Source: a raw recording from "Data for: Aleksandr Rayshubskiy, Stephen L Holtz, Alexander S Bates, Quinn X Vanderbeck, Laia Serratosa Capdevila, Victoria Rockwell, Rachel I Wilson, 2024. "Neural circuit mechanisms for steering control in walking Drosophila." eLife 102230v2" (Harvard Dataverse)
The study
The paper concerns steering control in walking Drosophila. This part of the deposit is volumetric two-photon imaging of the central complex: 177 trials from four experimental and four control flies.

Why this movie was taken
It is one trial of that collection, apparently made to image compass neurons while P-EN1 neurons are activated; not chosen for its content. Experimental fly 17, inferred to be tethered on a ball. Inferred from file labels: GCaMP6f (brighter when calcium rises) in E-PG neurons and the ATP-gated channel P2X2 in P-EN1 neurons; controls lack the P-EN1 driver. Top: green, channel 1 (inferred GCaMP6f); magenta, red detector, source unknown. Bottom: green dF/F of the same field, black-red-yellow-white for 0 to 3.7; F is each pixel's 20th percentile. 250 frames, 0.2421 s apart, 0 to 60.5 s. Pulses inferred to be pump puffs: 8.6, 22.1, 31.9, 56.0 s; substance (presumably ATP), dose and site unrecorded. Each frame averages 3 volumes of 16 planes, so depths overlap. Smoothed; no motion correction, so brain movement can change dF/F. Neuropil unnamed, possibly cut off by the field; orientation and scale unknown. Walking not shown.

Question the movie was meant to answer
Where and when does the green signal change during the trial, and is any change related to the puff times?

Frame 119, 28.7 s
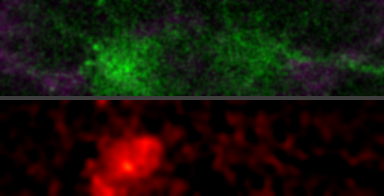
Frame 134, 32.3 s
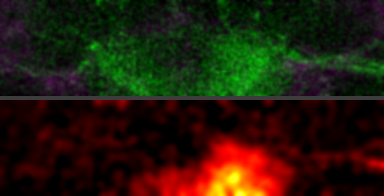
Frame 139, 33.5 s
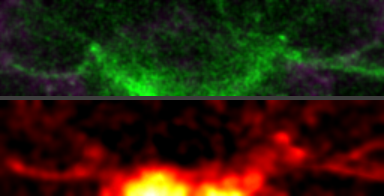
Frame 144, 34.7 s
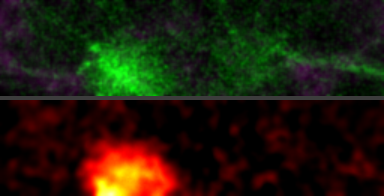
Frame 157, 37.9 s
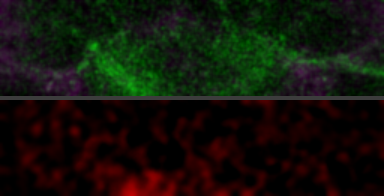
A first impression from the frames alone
Compass activity seems to jump between separated sectors at the third puff, not sweep. Seen: the first flank is high at 31.6 s, both flanks are weakly active with little along the edge between them at about 32.1 s, and the second flank dominates at 32.3 s. At puff 2 the active sector also changed with no visible passage. Established: ring attractor models allow a jump when strong input arrives far from the current bump, and a drift when it arrives nearby. Inference: locally strong P-EN1 drive may start a rival bump and extinguish the old one by inhibition. Each frame averages three volumes, the brain moved at 31.6 to 31.8 s and some wedges are hidden, so a rotation within one frame remains possible.

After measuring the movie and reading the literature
Chemical puffs send a fly's compass somewhere fixed
In one fly, after all nine puffs in two movies the internal compass signal was at the same place on its ring within about a second, as the source paper reports, but only one puff showed two separate lit spots with a dimmer gap, and the movie is too slow to tell a jump from a fast sweep.

The fly compass is a ring of E-PG cells with one bump of activity marking heading. P-EN1 cells feed it turn signals. Here, by the paper's Methods, ATP puffs excite P-EN1 cells carrying P2X2.

The test that the jump claim needs, single unaveraged volumes of the whole ring, cannot be run on this movie. The substitutes do not favour a jump overall. Two lit flanks with a dimmer bottom edge appear at 1 of 9 puffs in fly 17: the third puff here. At 4 of 9 puffs, including the other three here, the bottom edge is brighter in the crossing frame than old signal plus landing pattern predict (z 2.2-3.7). A passing bump would do that; so would a new bump that starts broad. Puff 2, cited by the first reader as having no visible passage, shows the bottom edge at 0.92 beside a right flank at 1.01.

The third-puff description itself holds. The left flank was dimming and drifting upward before the puff. In frame 133 left, bottom and right were 0.67, 0.44 and 0.80; in frame 134 the right was 2.47. Brain shift in frames 133-136 was at most 0.1 px.

Frame averaging could have produced this frame. It fits a blend of its neighbours (rms 1.22 noise units), and calcium decay keeps a silenced site glowing. Simulated sweeps of 0.1-0.5 s fit about as well as a jump. The ring is projected through depth and cut at the bottom, so wedges are hidden. I put a true jump at 0.45.

What stands is narrower. In fly 17 the bump was at one place, 321-333 deg, after 9 of 9 puffs, with a spread of 2-3 px against 36-38 px at random times. In trial 19, puff 1 had arrived within 10 deg in the puff frame after already closing in, and puff 3 started only about 49 deg away. Fly 19 is borderline (p=0.05), fly 23 is not significant (p=0.11), and the one control opened shows no fixed landing (p=0.50). P-EN1 as cause and inhibition of the old bump are untested here.

The source paper reports this. Its Figure 4 is described as showing ATP-evoked bump jumps and their rarity in controls, and its Methods give the constant landing place while also saying 'rotation'. PMC9286743 models distant input as a new bump appearing before the old one vanishes, and credits Kim et al. 2017 with matching experiments. Kim 2017 and Green 2019 were not opened. Nothing new is established; jump against fast sweep stays open.

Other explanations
1. Very fast rotation within one or two averaged frames (about 0.45). For: extra bottom-edge light in the crossing frame at 4 of 9 puffs; hidden or overlapping wedges at the cut edge; frame averaging; 'stimulus-locked rotation' in the Methods; the mixture test cannot exclude it. Against, at the third puff only: no bottom excess (z -1.3). A rotation over the top is also not excluded: top sectors are 1.5 noise units above the mixture, though pre-puff upward drift could explain this. The bottom excess could instead be a new bump that starts broad or nearer the bottom, so it does not prove a sweep.
2. Calcium decay plus averaging makes two successive bumps look simultaneous (likely contributes, about 0.6; compatible with jump or sweep). Frame 133 fits 0.57 x frame 132 + 0.32 x frame 134, rms 1.22 noise units.
3. Brain movement or focus change (below 0.03): lateral shift at most 0.1 px in frames 133-136 and red flat; axial movement unmeasured.
4. Spontaneous turn as the sole cause (below 0.05 across fly 17): dimming and drift preceded the third puff and trial 19 puff 1 was already closing on the landing place, but the fixed landing place at 9 of 9 puffs argues against it.
5. Jumps favoured by a distant start: not established; the single gap case started 101-133 deg away, while starts of 92-170 deg at the other three puffs here showed no gap.

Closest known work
Nearest opened: PMC12279373 (source). Same preparation, same puff-evoked jump to a fixed place. Left as new: nothing established; only the unresolved question of jump against fast sweep.
PMC9286743 (opened at passages): model in which, at large shifts, the new bump appears before the old one disappears, changing from smooth to jump near 90 deg, said to match Kim et al. 2017 (optogenetic stimulation of compass cells). Same idea as the first reader's; differs in direct compass-cell drive.
PMC5440168 (opened at passages): P-EN/E-PG circuit; visual cue jumps can reset the bump; no P-EN1 puff in the passages read.
PMC10881397 (opened at passages): P2X2 and ATP on PFL2 cells, another target.
PMC10881393 (opened at passages): visual bar jumps, not P-EN1 stimulation.
PMC11365315 (queried, no match).
Kim et al. 2017 and Green et al. 2019: not opened; known here only through citing papers.

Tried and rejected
Mixture residual as proof of a jump: rejected, since simulated sweeps of 0.1-0.5 s have overlapping residuals; the simulation assumes calcium kinetics and sector gains. My own first reading that puff 2 crossed with no passage: rejected after the bottom-edge count. Map displacement at puffs as evidence: mostly not unusual against random times (percentiles 0.38-0.95 in fly 17, 0.28-0.79 in fly 23), so only the landing spread is used. 'New site rises' traces: not used, since the site was chosen from post-puff frames. Brain movement: rejected as the cause. fly19 trial 11 maps: field-wide banding, not used. One simulation run failed on a code error and was fixed.

